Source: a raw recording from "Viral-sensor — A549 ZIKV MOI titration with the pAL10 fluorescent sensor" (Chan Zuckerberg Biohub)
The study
Live A549 human lung adenocarcinoma cells carrying the pAL10 fluorescent Zika-virus sensor were filmed in a multiplicity-of-infection (MOI) titration: an uninfected control well and wells given Zika virus at MOI 0.2, 1 or 5, with 16 fields per condition. It is part of a viral-sensor timelapse effort.

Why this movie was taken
It is one field of the MOI 0.2 well (well 06), the lowest dose; nobody chose it for what it shows, and it may be uneventful. Left panel: confocal fluorescence, white = pAL10. Right panel: label-free phase of the same field, one plane. From general knowledge, not the record: flavivirus sensors of this kind are anchored in the endoplasmic reticulum and move into the nucleus once the viral protease cuts them. There are 100 frames, 30 min apart, 0 to 49.5 h after the first frame; time since infection is not recorded. 0.412 µm per pixel. Fluorescence is a projection that may not span the full cell depth, shown at fixed contrast with gamma 0.7; the brightest parts can saturate. Bleaching, drift and focus are uncorrected. No separate nuclear or virus marker is shown. Fields of one well can overlap, so they are not independent replicates.

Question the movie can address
Does the sensor's brightness or distribution within cells change over time, in which cells and when, and do cell shape, number or phase appearance change?

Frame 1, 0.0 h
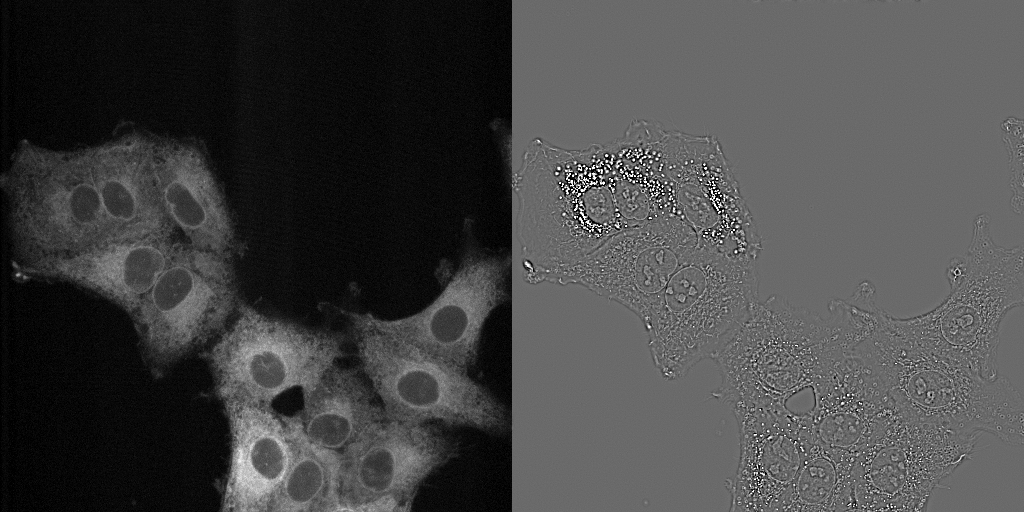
These A549 cells, an epithelial line from a lung adenocarcinoma, carry pAL10 as an uncut, membrane-held reporter. The sensor fills a fine cytoplasmic meshwork and traces a rim around each nucleus, as expected for a protein in the endoplasmic reticulum, whose membrane is continuous with the outer nuclear envelope. Zika virus translates its polyprotein and builds replication compartments on this same membrane. In sensors of this kind, the viral NS2B-NS3 protease cuts the tether and the freed fluorescent part enters the nucleus, so rising nuclear signal would report protease activity rather than virus entry itself.

About a dozen nuclei are visible, and all are darker than their surrounding cytoplasm, so no cell shows obvious sensor release yet. The faint nuclear signal is probably ER above or below the nucleus, or a little free reporter; lines within some nuclei look like envelope folds. Sensor level differs between neighbours, probably through unequal expression.

The cells are flat, spread and joined in an island beside open substrate, with clear nucleoli in phase. Two nuclei in the upper group, possibly sharing one cell, and a third beside them are surrounded by dense refractile granules, perhaps lipid droplets or lamellar-body-like vesicles. At MOI 0.2, Poisson statistics predict that roughly 18% of cells receive infectious virus initially, so later conversion could depend on spread.

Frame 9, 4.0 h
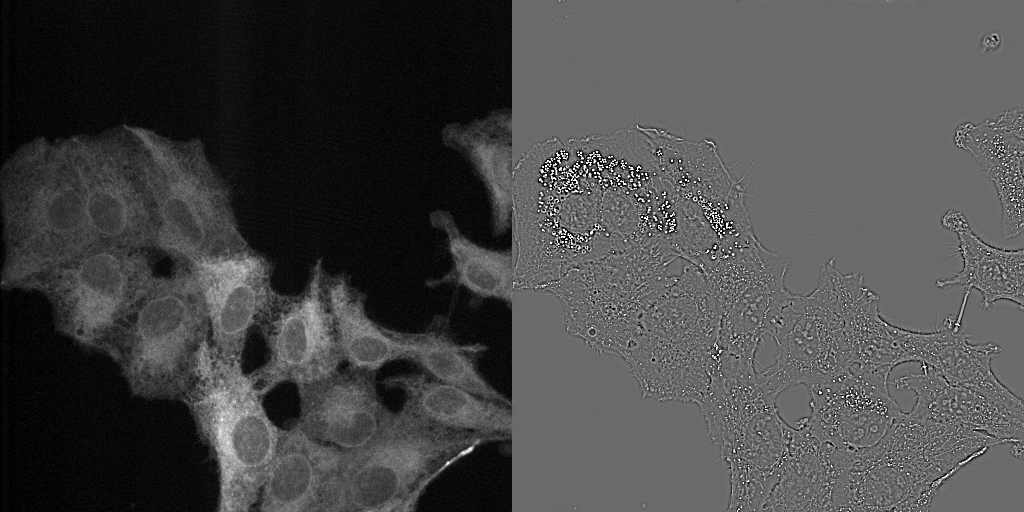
Three neighbouring cells in the lower group divide within four hours, so these cells are still cycling and show no obvious virus-induced damage. The first has narrowed by 0.5 h, leaving retraction fibres on the substrate while sensor-labelled ER crowds around a dark, chromosome-filled centre. By 1.5 h it has become two daughters with lobed nuclei outlined by the sensor, consistent with ER membrane rebuilding the envelope around separated chromatin. The other two are in mitosis at 2.0 h, have split by 2.5 h and are respreading by 3.5 h. A thin thread still joins two separating cells, probably daughters, and may be an intercellular bridge.

Mitotic brightening probably reflects ER packed into a thicker, smaller cell, not new sensor. Nuclei look less dark than at the start, but this appears in nearly every cell by 0.5 h, suggesting a focus shift more than protease cleavage. No nucleus outshines its cytoplasm. The granule-rich cells keep their granules and do not divide.

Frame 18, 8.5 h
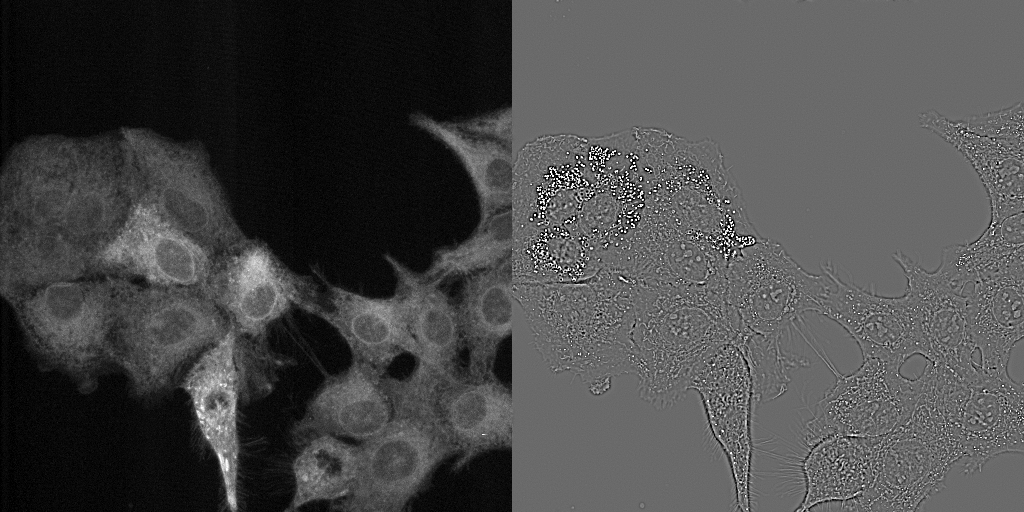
The A549 cells are still cycling and moving, with no sign of viral protease activity: interphase nuclei keep their sensor-labelled rims and none outshines its cytoplasm.

One granule-rich cell divides. Chromosomes exclude the sensor at 5.5 h, a cleft separates the halves at 6.0 h, and by 7.0 h both daughters are respreading with granules around their nuclei, so the granules are inherited by both rather than marking arrested or dying cells. Its neighbouring nucleus stays in interphase, which argues against my earlier idea that the two shared one cell, since nuclei in common cytoplasm usually enter mitosis together.

Between 8.0 and 8.5 h, two lower cells lose their smooth nuclear outline and contract around dark, irregular centres, leaving retraction fibres; they are probably in early mitosis. Their pulling in, together with a strongly labelled cell migrating toward the granule-rich group, opens a gap in the island still spanned by thin tethers. Farther along, another gap widens until about 7.0 h, then shrinks as neighbours spread.

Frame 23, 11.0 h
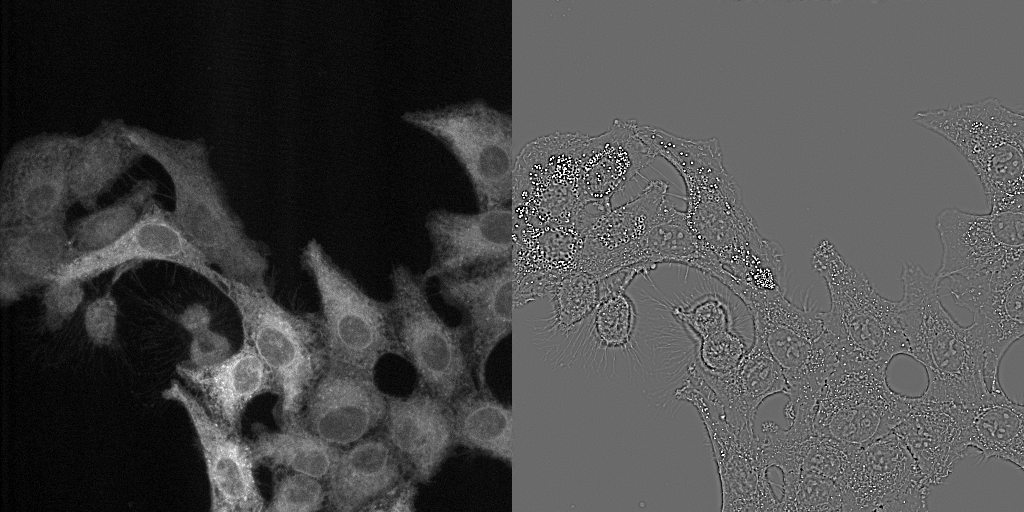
The A549 cells are in a burst of division, and the opening island comes from mitotic retraction rather than cell death. The two cells suspected of early mitosis do appear to divide: the strongly labelled spindle-shaped one has pinched into two by 9.0 h, and its daughters show clear sensor-lined nuclei by 9.5 to 10.0 h. A neighbour of the other loses its nuclear outline at 9.5 h and probably splits by 10.5 h. A second granule-rich cell separates by 10.5 h, and both halves keep granules.

Two broad lower cells, still flat at 10.0 h, pull in by 10.5 h and become two pairs of compact daughters by 11.0 h. Retraction fibres mark their former footprint, while the neighbour above stretches into an arch, probably under tension from its remaining adhesions. These new daughters stay dim and the spindle cell's stay bright, so sensor level is largely inherited.

No interphase nucleus outshines its cytoplasm, so protease release remains undetected. The clustering of divisions might reflect partial cell-cycle synchrony.

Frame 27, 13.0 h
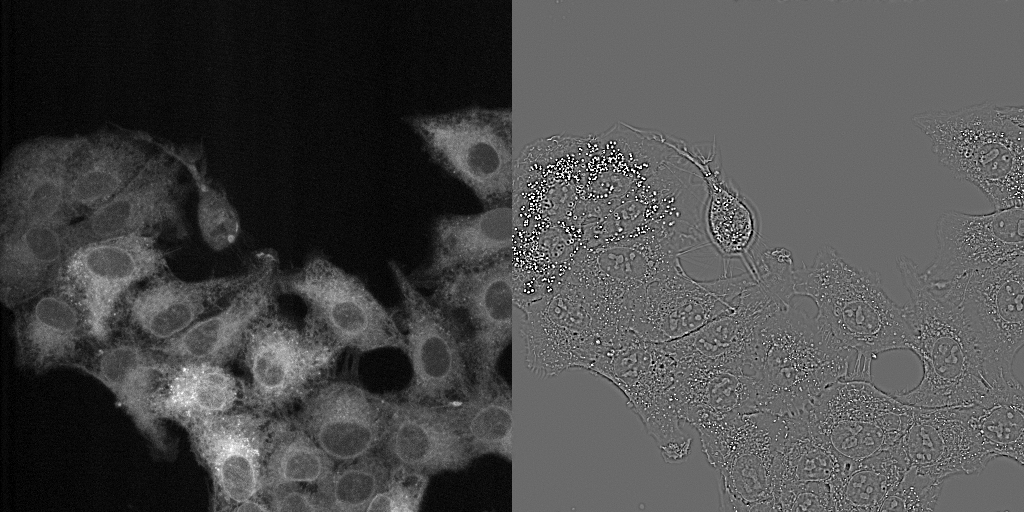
The newborn A549 daughters respread and reseal the island, which supports mitotic retraction as the cause of the opening. The two compact pairs flatten within 30 min, their sensor-lined nuclei are clear by 12.0 h, and neighbours meet across most of the gap by 12.5 to 13.0 h. The arched cell shortens and broadens as they fill in, as if tension on it has eased.

A granule-bearing cell on the free edge is still spread at 12.5 h but by 13.0 h has contracted into a teardrop held by a long tether and a few fibres. Mitotic entry, lost adhesion or early death could explain this; its small bright sensor spot does not decide between them.

One nucleus may show the first sensor release. In a cell that crawled into the field by about 9 h, the nucleus matched its neighbours at 11.0 h, but by 13.0 h it is evenly filled, its rim hardly visible, at about 0.8 of its cytoplasm's level against about 0.35 in the cell above. It does not yet outshine its cytoplasm, and it is partly cut off by the field edge. In several strongly labelled cells, the sensor gathers into a coarse, punctate mass beside a sensor-poor nucleus; similar puncta occur in uninfected wells, so they need no virus.

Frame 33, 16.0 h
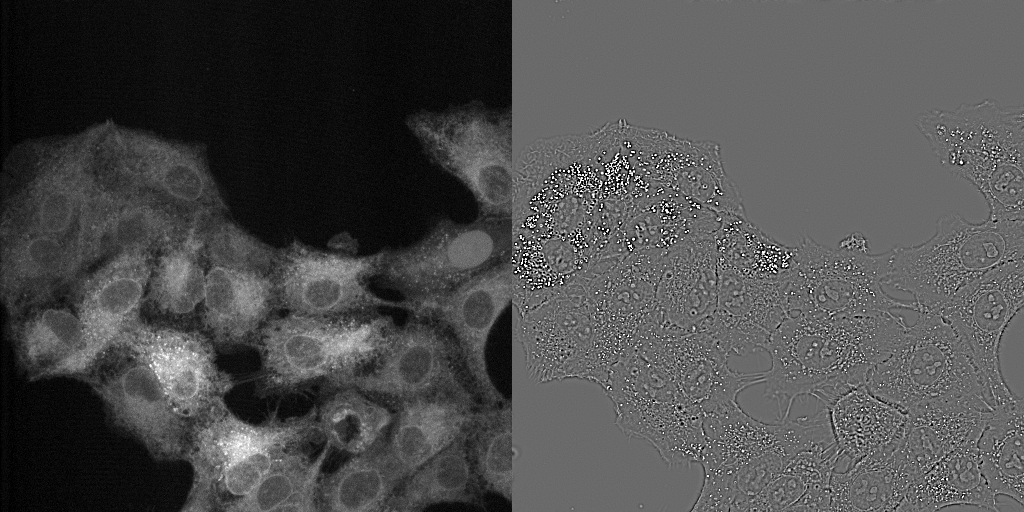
One A549 cell at the island's inner edge now looks like the first sensor converter. Its evenly filled nucleus climbs steadily, overtaking its own perinuclear cytoplasm at about 15.5 h and standing about 1.2 times above it at 16.0 h, whereas the neighbour above it stays near half its cytoplasm's level with a sensor-lined rim. A focus shift should affect neighbours too, so NS2B-NS3 cutting the ER tether, with the freed reporter entering the nucleus, is the likeliest explanation; a Zika reporter of the same design behaves this way in A549 cells (PMC5850402). No separate virus marker confirms it here. The cell remains spread with visible nucleoli, so any infection has not yet caused obvious damage.

The teardrop cell was dividing: two granule-bearing halves joined by a narrow neck at 13.5 h flatten into daughters by about 15.0 h. A broad lower cell has contracted around a dark, irregular centre by 16.0 h, probably in mitosis. Cells with coarse puncta keep dark nuclei, so puncta alone do not mark protease activity.

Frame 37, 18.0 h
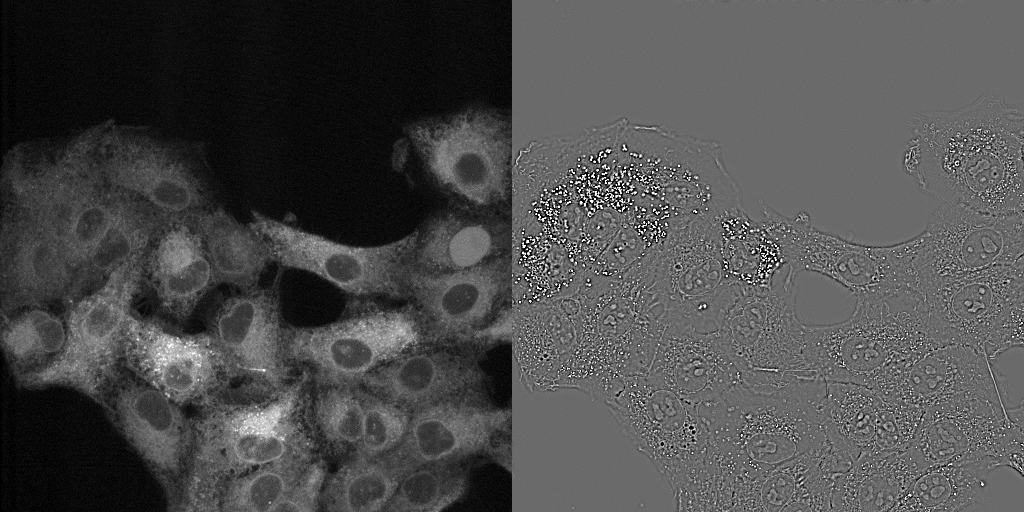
The suspected converter is still converting: between 16.0 and 18.0 h its nuclear sensor level rises by nearly a fifth while its cytoplasm loses about as large a share. The other interphase nuclei instead alternate between paler and darker together, probably with focus, and are clearly dark again at 18.0 h. That one-way transfer strengthens the case for reporter freed by NS2B-NS3 and retained in the nucleus. The cell remains spread with visible nucleoli, and no neighbour has joined it, so spread of infection is not yet detectable.

The rounded lower cell was in mitosis. It has split by 16.5 h, and its daughters flatten with sensor-lined nuclei by 18.0 h.

The island also rearranges. The gap below its centre fills as neighbours spread and the punctate cell extends a process across it. That process is drawn thin with a bright tip at 17.5 h, leaving only a fine strand at 18.0 h, perhaps a retracting protrusion. Meanwhile a free-edge cell elongates and smaller openings beneath it give way to one larger gap, suggesting remodelled contacts rather than cell loss.

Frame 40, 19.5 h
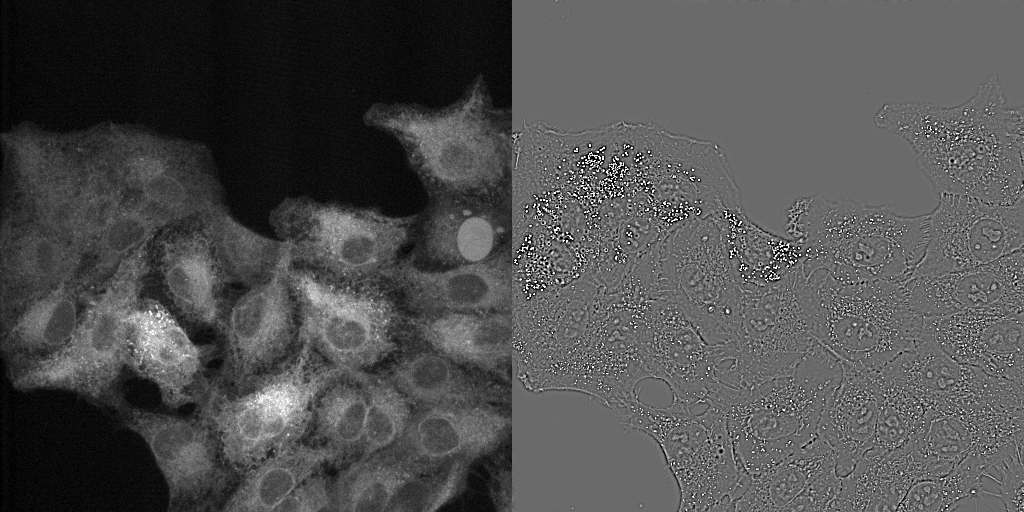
The suspected converter remains the only cell with a sensor-filled nucleus, so protease activity is not yet detectable in its neighbours, whose nuclei keep their sensor-lined rims. Its own nucleus brightens by roughly another sixth after 18.0 h, so release or import of reporter continues. A small, smooth, sensor-bright body lies beside the nucleus from about 18.5 h, and several by 19.5 h. These could be nuclear blebs, micronuclei or sensor-filled cytoplasmic bodies; the frames cannot separate them or link them to infection. The cell stays spread with visible nucleoli, so it shows no overt damage.

The A549 cells close the central gap by crawling. At 18.5 h thin, ruffled lamellipodia, nearly free of dense ER, enter it from the cells bordering it; only a small hole remains at 19.0 h, and it is sealed by 19.5 h. The elongated free-edge cell shortens and raises a ruffle at its outer margin, while a neighbouring granule-rich cell bends into a crescent. Another opening grows beneath the punctate cell as that cell pulls in, so contacts are being exchanged without visible cell loss.

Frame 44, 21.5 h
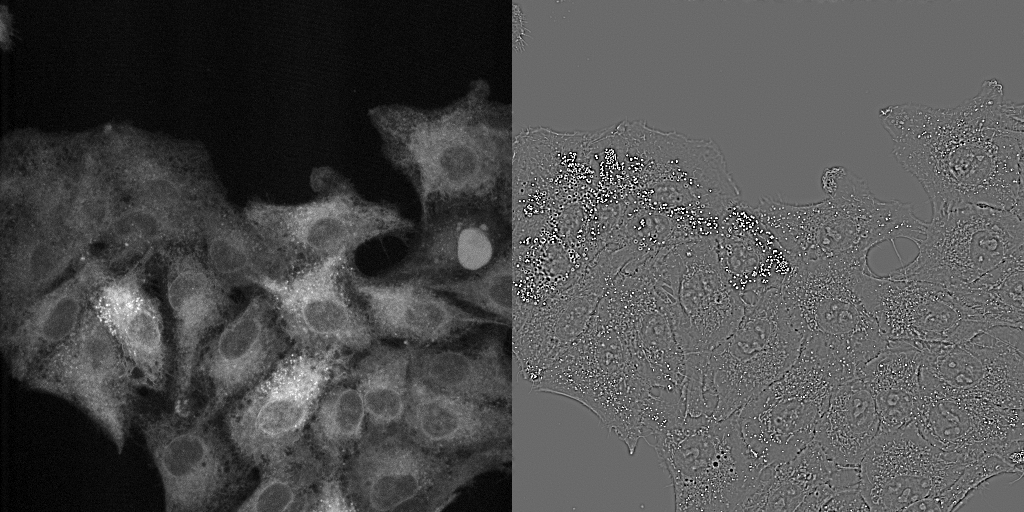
The suspected converter now loses cytoplasmic sensor: by 21.0 h its cytoplasm has dropped roughly a quarter from its 20.5 h level while its nucleus stays about as bright, as expected if the ER-held pool is being cut faster than it is replaced. It remains the only cell with a sensor-filled nucleus, so the evidence for viral protease activity has not spread; its neighbours' nuclei pale and darken together from one frame to the next, probably with focus. Small sensor-bright bodies persist close to its nucleus and could still be nuclear blebs, micronuclei or cytoplasmic bodies. The cell stays spread with visible nucleoli.

Beside it, the free-edge cell pulls away between 20.0 and 21.0 h, drawing retraction fibres across a new gap. By 21.5 h the gap is again enclosed, with a thin tether across it and a rounded ruffle on the edge cell's outer margin. This looks like contact exchange between motile cells, not infection-induced loss. The opening beneath the punctate cell shrinks and is closed by 21.5 h, and an elongating neighbour extends a long process with a bright tip there. No division is clear in this interval.

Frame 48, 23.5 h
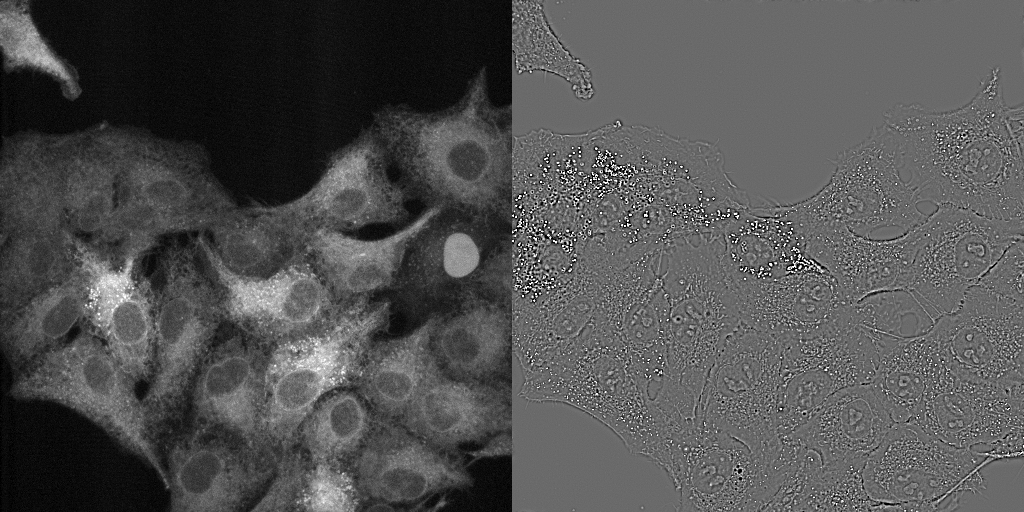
The suspected converter still has the only sensor-filled nucleus, so evidence of protease cleavage remains confined to one cell about 10 h after its nucleus first looked pale. The rounded sensor-bright bodies beside that nucleus are last clear at 22.0 h and gone from 22.5 h, leaving only fine puncta. Their loss argues against lasting micronuclei and fits transient blebs or cytoplasmic bodies better, although movement out of focus is possible. The cell stays spread with visible nucleoli.

Its neighbours are repolarising around it. The free-edge cell raises curled ruffles on both flanks at 22.0 h, then spreads toward the upper edge cell, dividing and narrowing the gap between them. The cell below it loses its long tail between 22.0 and 22.5 h and extends a new process along the converter's border. The punctate cell also extends a process that broadens by 23.5 h, probably into a new leading lamella. A strongly labelled cell crawls in across open substrate behind a ruffling tip, adding a cell by migration rather than division.

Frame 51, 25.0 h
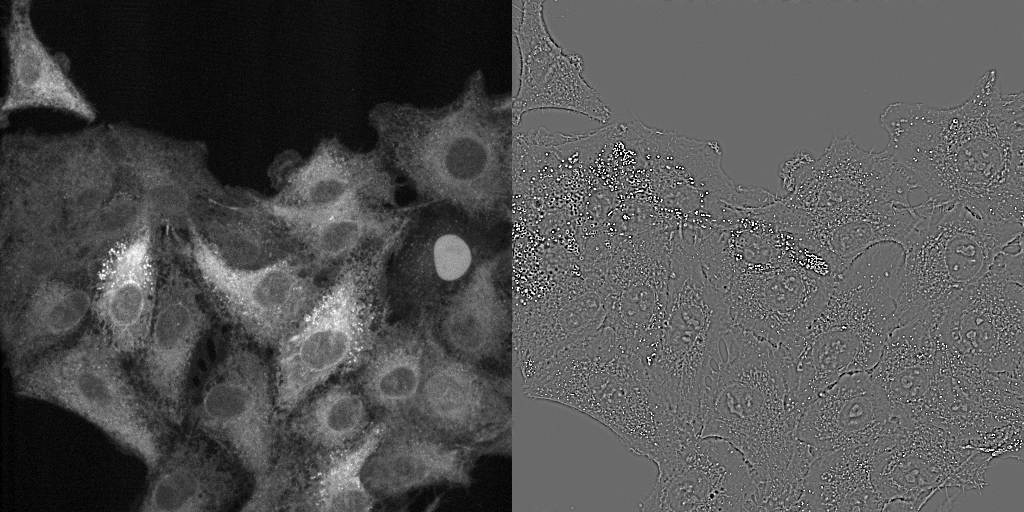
The suspected converter remains the only cell with a sensor-filled nucleus, so protease activity is still undetected in its neighbours. Their nuclei darken together at 24.5 h and pale again by 25.0 h, probably with focus, while the converter's stays bright above a dim cytoplasm. That cell remains spread with visible nucleoli.

The island's edge closes by protrusion. The upper edge cell reaches toward the granule-rich group at 24.0 h and then raises curled ruffles on its free margin, where its lamellipodium probably fails to stay attached. The gap between it and the cell below shrinks from a lens-shaped opening at 24.0 h to a small hole at 24.5 h, and is sealed by 25.0 h. The incoming migrant broadens its front and brings its nucleus into view, almost reaching the island.

In the punctate cells, bright bodies gather toward one side of the nucleus and extend along the cell margins. They look like discrete vesicles, perhaps endolysosomes holding reporter, and these nuclei remain sensor-poor.

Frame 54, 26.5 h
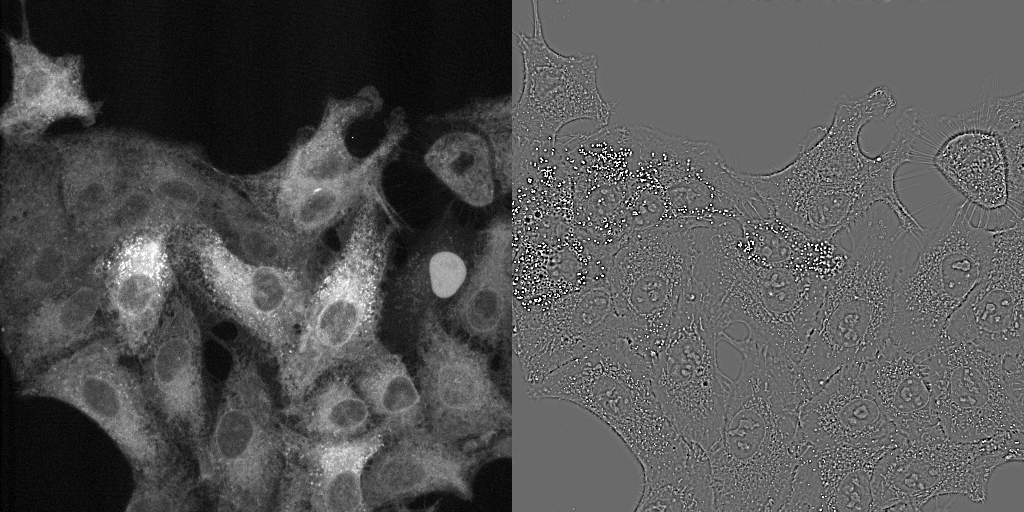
An A549 cell at the island's edge, above the converter, is probably entering mitosis, the first likely division since the pair that split by 16.5 h. It is still spread around a large, sensor-poor nucleus at 26.0 h, but by 26.5 h it has contracted around a small, irregular dark centre, probably condensed chromosomes, with retraction fibres radiating to its former footprint. That orderly rounding fits mitosis better than death, though separation is not yet visible. Its withdrawal turns a small hole beside it into a wide gap.

The converter remains the only cell with a sensor-filled nucleus and stays spread despite a changing nuclear outline, so protease activity is still undetected in its neighbours. The neighbouring upper edge cell thrusts out a process with a curled tip, while the punctate cell extends an ER-filled arm toward the edge cells. Below, small openings enlarge as cells pull apart. A short sensor-bright rod beside one edge-cell nucleus sharpens by 26.5 h; its identity is unclear, and that nucleus stays sensor-poor.

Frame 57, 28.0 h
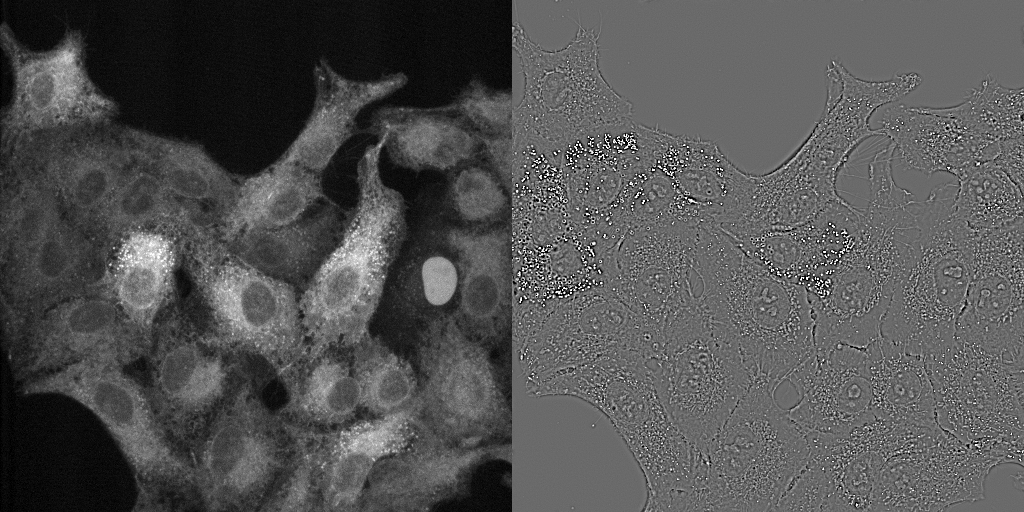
The cell suspected of mitosis has divided, confirming that its rounding was not death. Two compact daughters lie apart by 27.0 h, already respreading. Their nuclei look poorly defined and pale then, but by 27.5 h are dark with sensor-lined rims, so that brief paleness fits envelope rebuilding or overlying ER rather than protease release.

The converter remains the only cell with a sensor-filled nucleus, about 15 h after it first paled. It is still spread with clear nucleoli, showing neither detectable spread to neighbours nor overt damage.

The upper daughter meets a thin process from the edge cells at 27.0 h. By 28.0 h that link is gone and a gap opens, while the punctate cell's broad front narrows into an arm whose fine tip reaches toward this daughter, probably through a remaining adhesion under tension. The edge cell's outward process lengthens, then forks. Its perinuclear rod persists through 28.0 h, so it is a real structure, perhaps stacked ER membrane. Below, neighbours spread until only a small hole remains.

